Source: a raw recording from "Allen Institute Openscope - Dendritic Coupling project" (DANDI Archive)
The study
Awake head-fixed mice, free to run on a wheel, watch a screen while a two-photon mesoscope images two depths of a visual cortical area at once. Mice were habituated to Gabor-patch sequences and natural movies, whose patterns were violated in later sessions. The study asks whether coupling between apical dendrites and somata depends on how well visual input matches predictions.

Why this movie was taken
It is one excerpt of many recordings, not chosen for what it shows and possibly uneventful. Female mouse 621603 (Rbp4-Cre;Camk2a-tTA;Ai93, 161 days old), posteromedial visual area; GCaMP6f in layer 5 pyramidal neurons, brighter when calcium rises with activity. Left panel: nominal depth 25 um, aimed at apical dendrites. Right: 265 um, aimed at cell bodies. A bright cell can ghost at the same spot in the other panel (crosstalk). Blank screen 0 to 9.8 s, then regular Gabor sequences ('rotate' block; four 0.3 s images, 0.3 s blank, every 1.5 s) to 44.4 s, no violations. Recorded running speed is 0 throughout. Planes recorded at 10.7 Hz, three raw frames averaged per movie frame (about 0.28 s), so brief events are blurred. Motion-corrected and denoised by the authors; fixed contrast set separately per panel; may be rotated or mirrored. Scale not recorded.

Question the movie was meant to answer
How does calcium activity in each plane behave during the blank screen and the regular Gabor sequences, and do the two planes change together?

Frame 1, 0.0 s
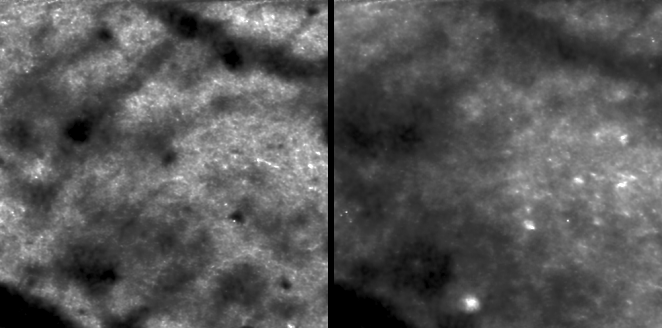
Layer 5 pyramidal neurons are at rest before patterned stimulation, with the mouse still and the screen blank. Each neuron sends an apical dendrite toward the pia, where it branches into a tuft in layer 1. From other work, the tuft receives much long-range feedback, while basal dendrites near the soma receive more local and feedforward input. Somatic spikes can propagate up the trunk, and dendritic calcium spikes can drive bursts at the soma, so the two compartments can act together or separately. GCaMP6f reports the calcium entering during either event. The regular Gabor sequences will test whether expected input moves both compartments together.

In the shallow plane, tuft branches form a dense felt with a few bright fine segments, interrupted by unlabelled blood vessels; the largest vessel also shadows the deep plane. In the deep plane, one bright rounded body near the tissue edge could be a soma, while the small irregular spots in the close-up could be somata or apical trunks cut in cross-section. At 265 µm many layer 5 somata probably lie deeper still, leaving diffuse neuropil between the spots. One frame cannot separate active cells from those with high resting calcium or strong expression, so this is only a baseline.

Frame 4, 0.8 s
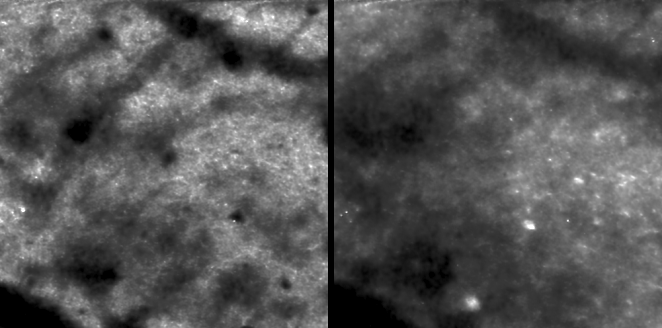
A few layer 5 processes are returning to rest after calcium events that probably began before the movie, so spontaneous activity continues under the blank screen. In the deep plane, two spots in the brighter neuropil fade, most of the drop coming in the first 0.3 s. Several fine tuft segments in the shallow plane dim over the same period. That speed fits calcium clearance and GCaMP6f decay. The fading structures do not sit at matching positions, which argues against simple crosstalk. They could be trunk and tuft of the same cells or separate neurons active together; their connection is not visible.

The two compartments do not only change together: a small tuft spot near the lateral border of the shallow plane brightens by 0.6 s and stays bright, with no clear deep partner. This may be a local dendritic event, or its trunk may lie outside the imaged plane. The other deep spots stay nearly steady, suggesting high resting fluorescence or sustained activity.

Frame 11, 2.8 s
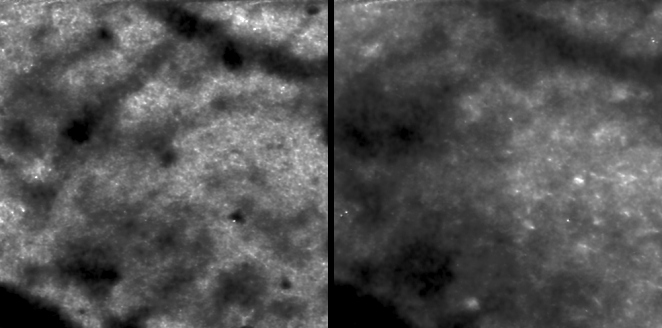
Layer 5 neurons keep firing spontaneously under the blank screen, and one event involves both depths. At 1.1 s an elongated deep profile, perhaps a soma with a process or an apical trunk cut obliquely, lights up together with fine tuft branches beside a small vessel in the shallow plane. Both peak near 1.4 s and are almost gone by 2.2 s. Their positions are offset, the shapes differ, and neither leaves a ghost at its own position in the other plane, so crosstalk is unlikely. A shared apical tree is a good guess, with calcium entering during back-propagating spikes or a dendritic spike; at this frame rate, which compartment led cannot be told.

A second deep cell or process, far across the field, brightens at 2.2 to 2.5 s and fades by 2.8 s without a clear tuft partner. Its tuft may be outside the shallow plane or only weakly engaged. The rounded body near the tissue edge dims steadily, and a profile at the lower edge of the brighter neuropil, steady until 0.8 s, also loses most of its signal by 2.8 s. Part of the early brightness of both was therefore activity, not strong expression. The lateral tuft spot has lost most of its extra brightness, making it a transient.

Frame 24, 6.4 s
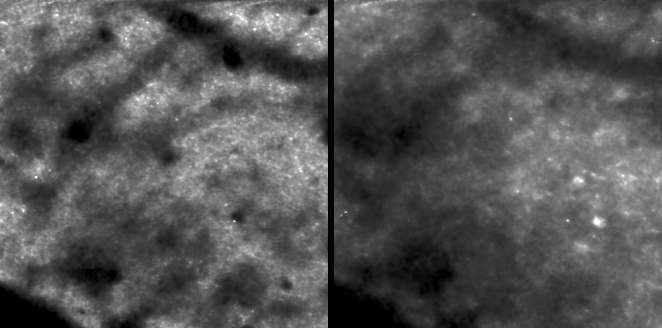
A layer 5 neuron has probably begun a sustained burst under the blank screen. In the brighter deep neuropil, a compact rounded profile, probably a soma or a thick apical trunk in cross-section, goes from faint at 4.5 s to strongly bright by 5.3 s and stays so through 6.4 s. A single spike's GCaMP6f signal would largely decay within that time, so repeated spikes probably keep calcium entering. A neighbouring profile brightens more weakly, is strongest near 5.9 s and is fading by 6.4 s; it could share local input or belong to the same cell.

No comparably bright tuft segment appears in the shallow plane during this burst. Back-propagating spikes may fail to recruit the tuft, or its branches may lie outside the plane or be lost in the dense felt.

The rounded body near the tissue edge fades almost into the background by 5.3 s, so most of its early brightness was calcium activity rather than strong expression.

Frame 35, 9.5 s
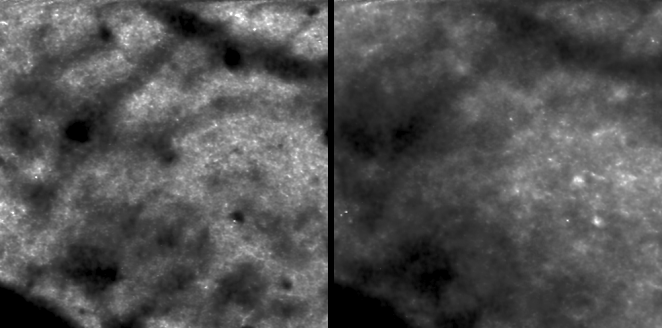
The layer 5 neuron that was bursting has not recovered and now fires harder under the blank screen. Its compact deep profile dims only slightly from 6.7 to 7.3 s, still far above its resting level, then jumps to its brightest yet within one frame, at 7.8 s. It stays high at 8.4 s and is dim by 9.5 s. Low-rate spiking probably held calcium up through the plateau, with a tight group of spikes added on top.

A second profile, at the edge of the brighter deep neuropil, flashes at the same 7.8 s and has mostly decayed by 8.4 s. A third, more diffuse one, toward the large vessel, peaks near 8.4 to 8.7 s. Shared input could align the first two, but one coincidence may be chance.

The only clear tuft counterpart is a weak spot at the bursting profile's own position, so it is probably crosstalk. The diffuse background of both planes also rises a few percent to 7.8 s and falls back by 9.5 s. In the deep plane the rise is about as large over dark, poorly labelled areas as over bright tissue, so a shared optical or blood-volume effect explains it as well as neuropil activity. All of this precedes the Gabors, so it is not evoked by them.

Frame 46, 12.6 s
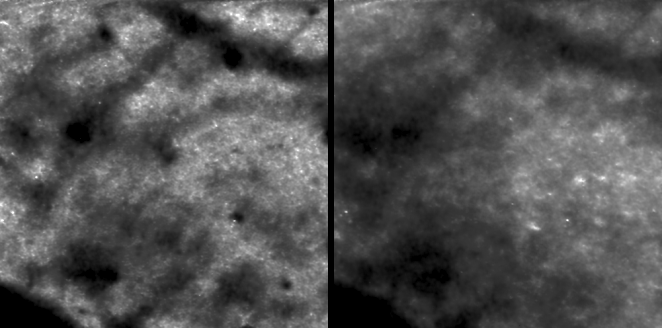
The Gabor sequences start at 9.8 s, yet the layer 5 population shows no obvious common response in either plane. Individual neurons or processes keep switching on and off, as they did under the blank screen. In the deep plane, a compact profile that was bright at 9.5 s fades mostly by 10.6 s, so its activity began before the first image and is not a stimulus response. An elongated profile in the upper part of the bright neuropil is strongest near 11.2 to 11.5 s and has dimmed by 12.6 s. Another, at the lower edge of that neuropil, is faint at 12.0 s and bright by 12.6 s, probably a tilted trunk or a soma with a process.

The last event falls within the second sequence, but one occurrence cannot separate a visual response from spontaneous firing; repetition at the same phase would. The tuft plane stays nearly steady, with no clear partner, so these deep events again lack visible tuft recruitment.

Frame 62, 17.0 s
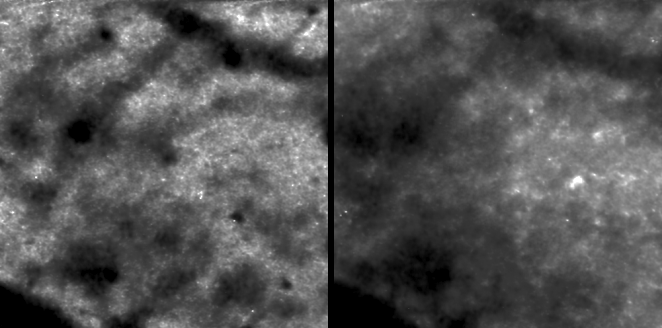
Layer 5 neurons in the deep plane fire mostly one after another, apart from one pair, and no profile visibly repeats its activity with each Gabor sequence. At 12.8 s the elongated profile at the lower edge of the brighter neuropil jumps to its peak together with a second one farther lateral; both have mostly faded by 14.0 s. The first was already rising before this sequence began near 12.8 s, so the first Gabor did not start it. A compact profile higher up, perhaps a soma or thick trunk, is strongest at 14.0 s and decays to a weak residue by 15.6 s. It does not fire strongly again through 17.0 s, although two more sequences have begun, which favours ongoing or sparse, unreliable activity.

By 17.0 s the long-steady central profile and an adjoining patch have brightened sharply, probably from a new group of spikes.

The tuft plane shows no clear partner for the 12.8 s pair or the 14.0 s event. At 17.0 s a tiny cluster and a fine segment near the small upper vessel brighten there, offset from the deep profile. Crosstalk is unlikely, but one coincidence does not establish that they belong to the same cell.

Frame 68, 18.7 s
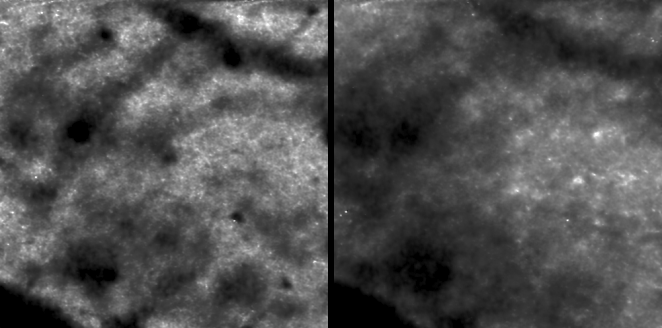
Layer 5 neurons now fire in a staggered relay across the deep plane, and two of these bouts coincide with brief tuft activity. The central profile and its adjoining patch stay bright to 17.3 s, then drop sharply by 17.6 s. A small neighbour and a profile at the neuropil's edge flare at 17.3 s and fade by 17.9 s. Two others follow, peaking around 17.9 to 18.2 s: one loses most of its calcium by 18.4 s, while the other declines more slowly, perhaps because it fired more spikes or spiked for longer. The faster one is the profile that flashed at 7.8 s, so it can fire just as strongly under a blank screen.

In the tuft plane, the small cluster seen at 17.0 s fades with the central deep profile. Another short segment lights up at 17.9 s, peaks at 18.2 s and is gone by 18.7 s, alongside the later deep events but far from their positions. Shared apical trees or common input could explain this timing, as could chance.

The later bouts fall within the sequence starting near 17.3 s. Different cells might prefer different Gabors, but only repetition at the same phase would show it.

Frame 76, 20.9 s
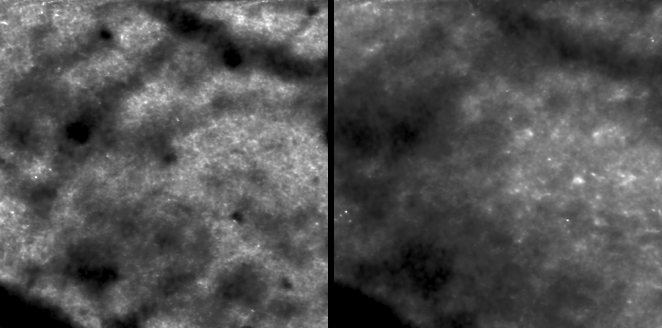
Two separated tuft branches of layer 5 neurons now fire together, the strongest event so far in the shallow plane. A short segment and a crescent-shaped one near the tissue edge are faint at 19.0 s, intensely bright by 19.3 to 19.6 s, weaker by 20.1 s and near baseline by 20.7 s. Their shared timing suggests branches of one tree, perhaps during a dendritic calcium spike or burst-driven back-propagation, though common input to two cells would look similar. A faint spot, about a fifth as strong, appears in the deep plane at the matching position of each branch, so both spots are probably crosstalk rather than somatic partners.

No comparable deep event accompanies them: the upper and medial-edge profiles lose calcium by 19.6 s, while the central profile remains bright. One deep profile brightens modestly by 20.9 s, after the tuft event. In mouse V1, nearly all tuft events were also seen in the parent soma (PMC6974354), so a soma outside the deep plane is likelier than a tuft acting alone.

The event begins about half a second into the sequence starting near 18.8 s, and has not restarted at that phase of the next by 20.9 s, arguing against a reliable stimulus response.

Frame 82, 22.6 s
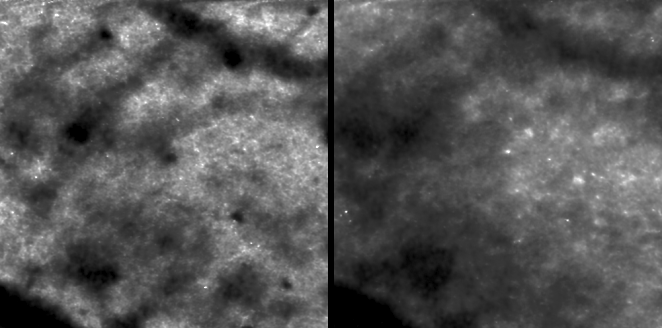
The deep layer 5 population is mostly quiet for over a second, then one cell or process fires abruptly. At the medial edge of the brighter neuropil, a compact profile, either a small soma or an apical trunk in cross-section, stays faint through 22.3 s and is strongly bright by 22.6 s. Such a fast rise fits a fresh group of spikes. The broader profile just above it behaves differently: it has brightened slowly over the past two seconds and is now at its highest, which fits low-rate firing or gradually rising neuropil signal better than a burst.

A few tiny tuft segments also brighten in the shallow plane by 22.6 s, one beginning by 22.3 s. They are scattered and far from the deep profile, and nothing comparable lights up at its matching position, so crosstalk is unlikely. They probably belong to several trees, and their link to the deep cell is unknown.

The deep event comes about 0.8 s into the sequence starting near 21.8 s. The same profile stayed faint at a similar phase of the previous sequence, so it is not responding to every presentation.

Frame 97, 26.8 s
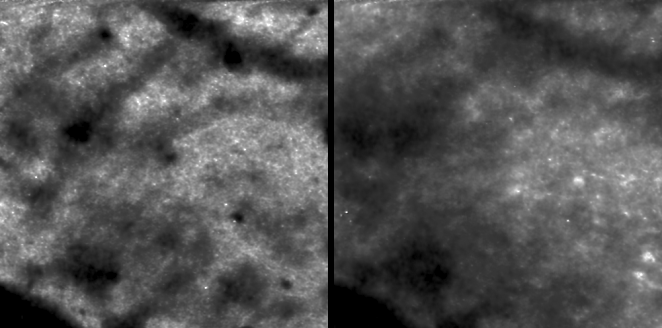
Layer 5 neurons in the deep plane keep firing in brief, local bouts, and one coincides with tuft activity. The medial-edge profile that fired at 22.6 s has lost most of its calcium by 23.5 s, when another at the lateral border is intensely bright; that one decays by 24.6 s. At 23.7 to 24.0 s a deep profile in the far corner, the place that fired at 2.5 s, lights up together with fine tuft branches near it, and both fade by 24.6 s. Their offset and different shapes make crosstalk unlikely, so a shared apical tree is a good guess; at 2.5 s no such branch joined, so the tuft may be recruited only sometimes.

Another deep profile, between neuropil and vessel, peaks at 24.9 s. The lower medial-edge profile that fired at 7.8 and 18.2 s fires again at 26.3 s and is weaker at 26.8 s. By then two nearby profiles, silent at 26.3 s, have lit up together, perhaps neighbouring cells with shared input or parts of one cell.

A thin tuft branch near the opposite corner brightens at 24.0 s, peaks at 24.3 s and is gone by 24.9 s without a deep partner. These bouts involve different cells at different sequence phases, so a reliable response to the Gabors still does not emerge.

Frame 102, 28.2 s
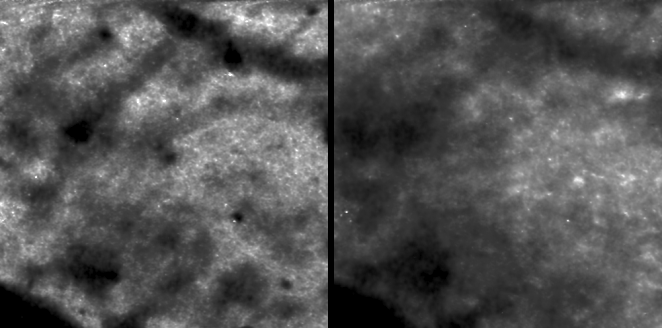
The neighbouring pair of deep layer 5 profiles stops firing and clears its calcium at different rates. The lower one is nearly dark by 27.1 s, while the upper stays bright until then and fades to a weak residue by 27.9 s. The mismatch favours separate cells, one spiking longer, although thin and thick parts of one cell could also clear differently. The lower medial-edge profile fades too, while the central profile stays steady.

At 28.2 s another cell or process fires abruptly near the large vessel: an elongated profile with a thin extension, faint at 27.9 s, brightens within one frame, probably from grouped spikes. In the tuft plane, small spots beside two vessels brighten by 28.2 s, offset from the deep profile. Crosstalk is unlikely, but shared trees are only a guess.

This burst comes about 0.4 s into the sequence starting near 27.8 s. The earlier pair has not refired near its previous phase, so Gabor locking remains unsupported.

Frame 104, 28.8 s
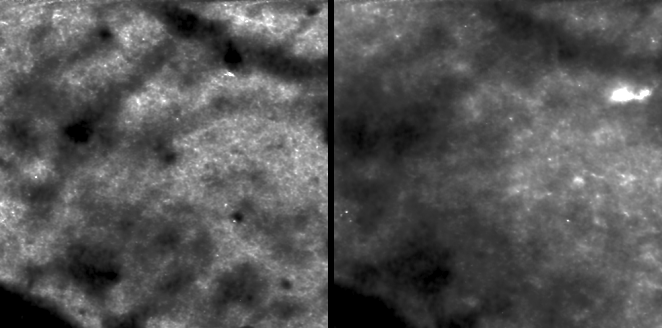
One deep layer 5 neuron is now firing a strong, prolonged burst, and a tuft branch brightens with it. The elongated profile near the large vessel, already active at 28.2 s, is intensely bright by 28.5 s, and its bright area is larger still at 28.8 s. Calcium entering faster than it is cleared over at least 0.6 s fits repeated spikes better than a single one. The body and its thin extension brighten together, suggesting a soma with a dendrite or an obliquely cut trunk. Saturated display hides the true peak, and the apparent widening is probably glow, not swelling.

In the tuft plane, the spot beside the upper vessel becomes a short, bright crescent over the same frames. It lies well away from the deep profile's position, so crosstalk is unlikely. Their joint rise strengthens the guess of a shared apical tree, without proving it.

The surrounding neuropil and central profile stay steady, so the current Gabor sequence is not driving a broad response.

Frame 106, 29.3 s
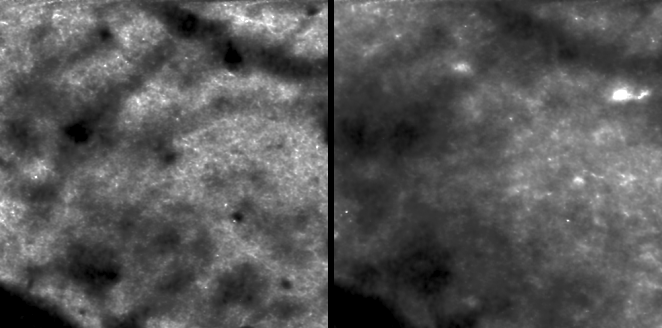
The bursting deep layer 5 neuron is now firing less or has stopped, and its calcium is being cleared. The elongated profile near the large vessel shrinks only slightly by 29.0 s and more clearly by 29.3 s. The link between body and extension thins as its glow recedes, while the body is still saturated. The tuft crescent weakens by 29.0 s and is nearly gone by 29.3 s. If both belong to one tree, this earlier loss fits a thin branch, whose high surface-to-volume ratio speeds calcium removal, or a tuft engaged only early in the burst. Saturation hides early decay in the deep profile, so the difference may be exaggerated.

Another deep cell or process, across the field beyond the brighter neuropil, fires by 29.3 s without a clear tuft partner. It starts rising weakly at 28.8 to 29.0 s, before the next sequence, but its largest step falls in the frame beginning at about that sequence's onset. At 0.28 s per frame a contribution from the first Gabor cannot be excluded. The same profile was active near 8.7 s under the blank screen, so it does not need one.

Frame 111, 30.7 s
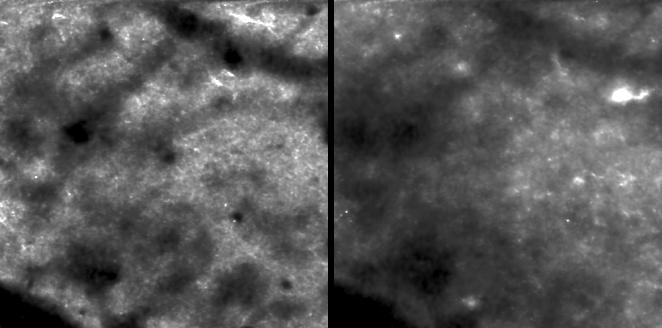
The bursting deep layer 5 neuron fires again after only a partial decline. Its profile near the large vessel shrinks slightly until 29.9 to 30.2 s, then brightens and spreads by 30.7 s. Calcium stayed high for over a second, so the cell probably kept spiking at a lower rate rather than stopping, as I allowed earlier.

In the tuft plane, branches on both sides of the large vessel start brightening by 30.4 s and are strong by 30.7 s, along with a thin deep process below that vessel. The process differs in shape from the branches and reaches where no tuft branch is bright, so crosstalk can explain only part of it; it could be their trunk.

A separate tuft branch at the lateral border flares at 29.9 s and fades by 30.7 s; its faint deep match is probably crosstalk. Near 30.2 s two other deep bodies peak without a clear tuft partner: the profile that fired at 29.3 s, now brighter still, and the rounded body near the tissue edge, probably a soma, active for the first time since the opening seconds.

The renewed burst comes over a second into its sequence, unlike the first at about 0.4 s, which argues against Gabor locking.

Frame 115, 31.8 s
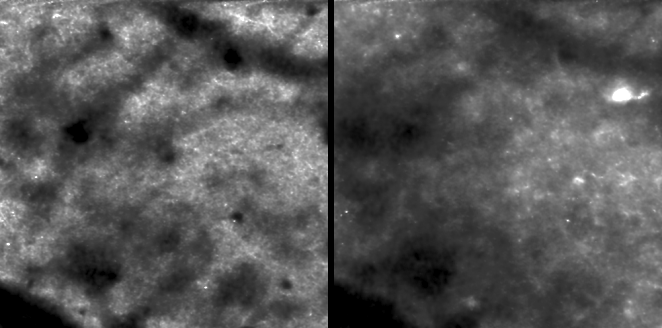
The prolonged burst outlasts the tuft event beside it. The deep layer 5 profile near the large vessel stays saturated throughout and is largest near 31.0 to 31.3 s. By 31.6 to 31.8 s its extension is thinner and its glow slightly smaller, so calcium is probably starting to fall, though saturation hides how far.

The tuft branches on both sides of the vessel are still strong at 31.0 s, weaken sharply by 31.3 s and are nearly at baseline by 31.8 s. The thin deep process below them fades on the same schedule, leaving a faint residue. This strengthens the link between process and tuft, since their shapes match poorly for simple crosstalk. It weakens the case that the bursting cell owns those branches, unless its tuft was engaged only briefly or clears calcium faster.

A small bright deep spot in the corner across the field peaks at 31.0 to 31.3 s, and another near the opposite border brightens by 31.0 s and is gone by 31.8 s. Both rise near the start of the sequence beginning at 30.8 s, but the first was already active a second earlier and the wider neuropil does not follow, so no population response to the Gabors is visible.

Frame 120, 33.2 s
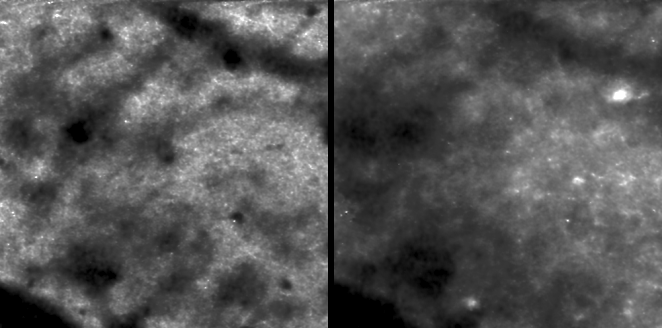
The bursting deep layer 5 neuron has probably stopped firing strongly, or now fires at a much lower rate, and calcium is being cleared. Its extension near the large vessel dims gradually and is weak by 33.2 s, while the saturated core shrinks but stays bright. The thin part probably clears faster because of its high surface-to-volume ratio. The slow overall decline fits a heavy calcium load or a few remaining spikes.

The thin process below the large vessel flashes briefly at 32.4 s and is back to a faint residue by 33.0 s. This time no tuft branch flares comparably, so crosstalk explains this event poorly, and the process can apparently be active without strong tuft engagement. The flash falls roughly 0.1 to 0.4 s after the sequence onset near 32.3 s, a delay a visual response could have. Its earlier flare began before a sequence started, however, so one match is not convincing.

The rounded deep body near the tissue edge, probably a soma, fires again, starting to brighten by 33.0 s and clear by 33.2 s, again without an obvious tuft partner.

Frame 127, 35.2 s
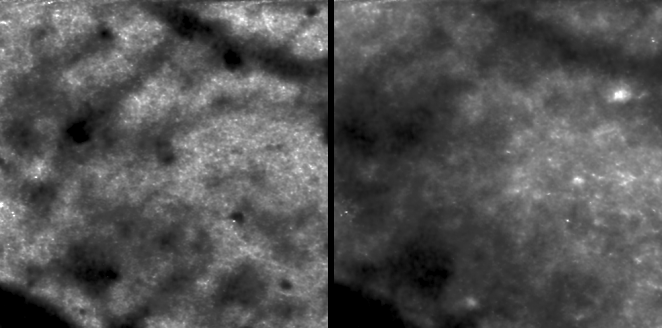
The previously bursting deep layer 5 neuron keeps clearing calcium without another burst. Its core near the large vessel shrinks and dims gradually, losing about half of its extra signal over two seconds, though its centre is still saturated at 35.2 s. Its thin extension has fallen almost to its level before the burst, so what remains visible there is mostly resting fluorescence. The thin process has therefore cleared well ahead of the core, which fits its high surface-to-volume ratio. The core's slow fall fits a heavy calcium load, occasional spikes or both.

The rounded body near the tissue edge, probably a soma, peaks at 33.5 s and weakens by 34.1 s. It brightens again, less strongly, at 34.6 s, about 0.8 s into the sequence starting near 33.8 s, then fades to a residue by 35.2 s. Its previous bout began about 0.9 s into its sequence and the one near 30.2 s at a similar delay, so a weak preference for that part of the sequence is possible. It skipped the sequence between them, so the match is far from reliable.

The tuft plane stays largely quiet, with no strong branch event matching either cell. The central deep profile also holds steady, indicating no shared population response.

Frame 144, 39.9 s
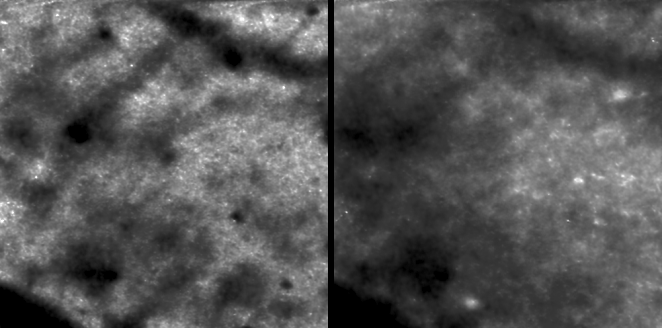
Layer 5 activity stays sparse, with local bouts in both planes on top of a slow recovery. The profile near the large vessel dims gradually to 39.9 s without an obvious new burst, still above rest; its extension is back at its pre-burst level. GCaMP6f alone would usually decay faster after firing stopped, so low-rate spiking or slow calcium removal after the heavy load is likely.

The profile at the lower medial edge of the neuropil, active at 7.8, 18.2 and 26.3 s, fires again at 35.5 to 35.8 s and is back near rest by 36.3 s. Its bouts fall at different sequence phases, one of them under the blank screen. A blurred profile between neuropil and vessel, the one that fired near 30.2 s, brightens again at 38.5 to 38.8 s.

The rounded body near the tissue edge fires from 39.1 s, strongest at 39.7 s. Its bouts tend to start in the middle or later part of a sequence, but it skipped the two before this one, so any visual response is unreliable.

In the tuft plane, several small segments strung along the lateral border brighten together at 36.3 to 36.9 s, probably branches of one tree. They leave no deep match and coincide with no strong deep event, so their soma may lie outside the deep plane.

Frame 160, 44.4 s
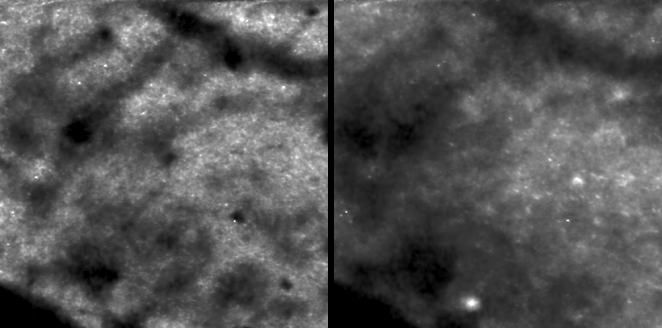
The rounded deep body near the tissue edge, probably a layer 5 soma, keeps firing in separate bouts. It rises at 40.5 to 40.8 s, rises slightly again near 41.6 to 41.9 s and most strongly at 43.6 to 43.9 s, so new spikes add calcium before the old load clears. Two tuft spots near the tissue edge brighten with the 40.8 s bout but not with the stronger one at 43.9 s, so they are poor candidates for its tuft. Its larger bouts begin in the middle part of a sequence, but the small rise at 41.6 s comes earlier, so a visual response remains possible but unreliable.

The strongest tuft event here is at the lateral border, where the branches that flared at 29.9 s flare again at 40.2 to 40.5 s and fade by 41.3 s. The faint deep match is again probably crosstalk, so the soma was probably not in view either time. Both flares begin about 0.3 to 0.4 s into a sequence, but none of the six sequences between them evoked one.

A beaded, oblique deep process beside the brighter neuropil peaks at 43.0 s and is nearly gone by 44.4 s, probably a dendrite carrying a brief calcium event without a tuft match. The cell near the large vessel has cleared most of its calcium.

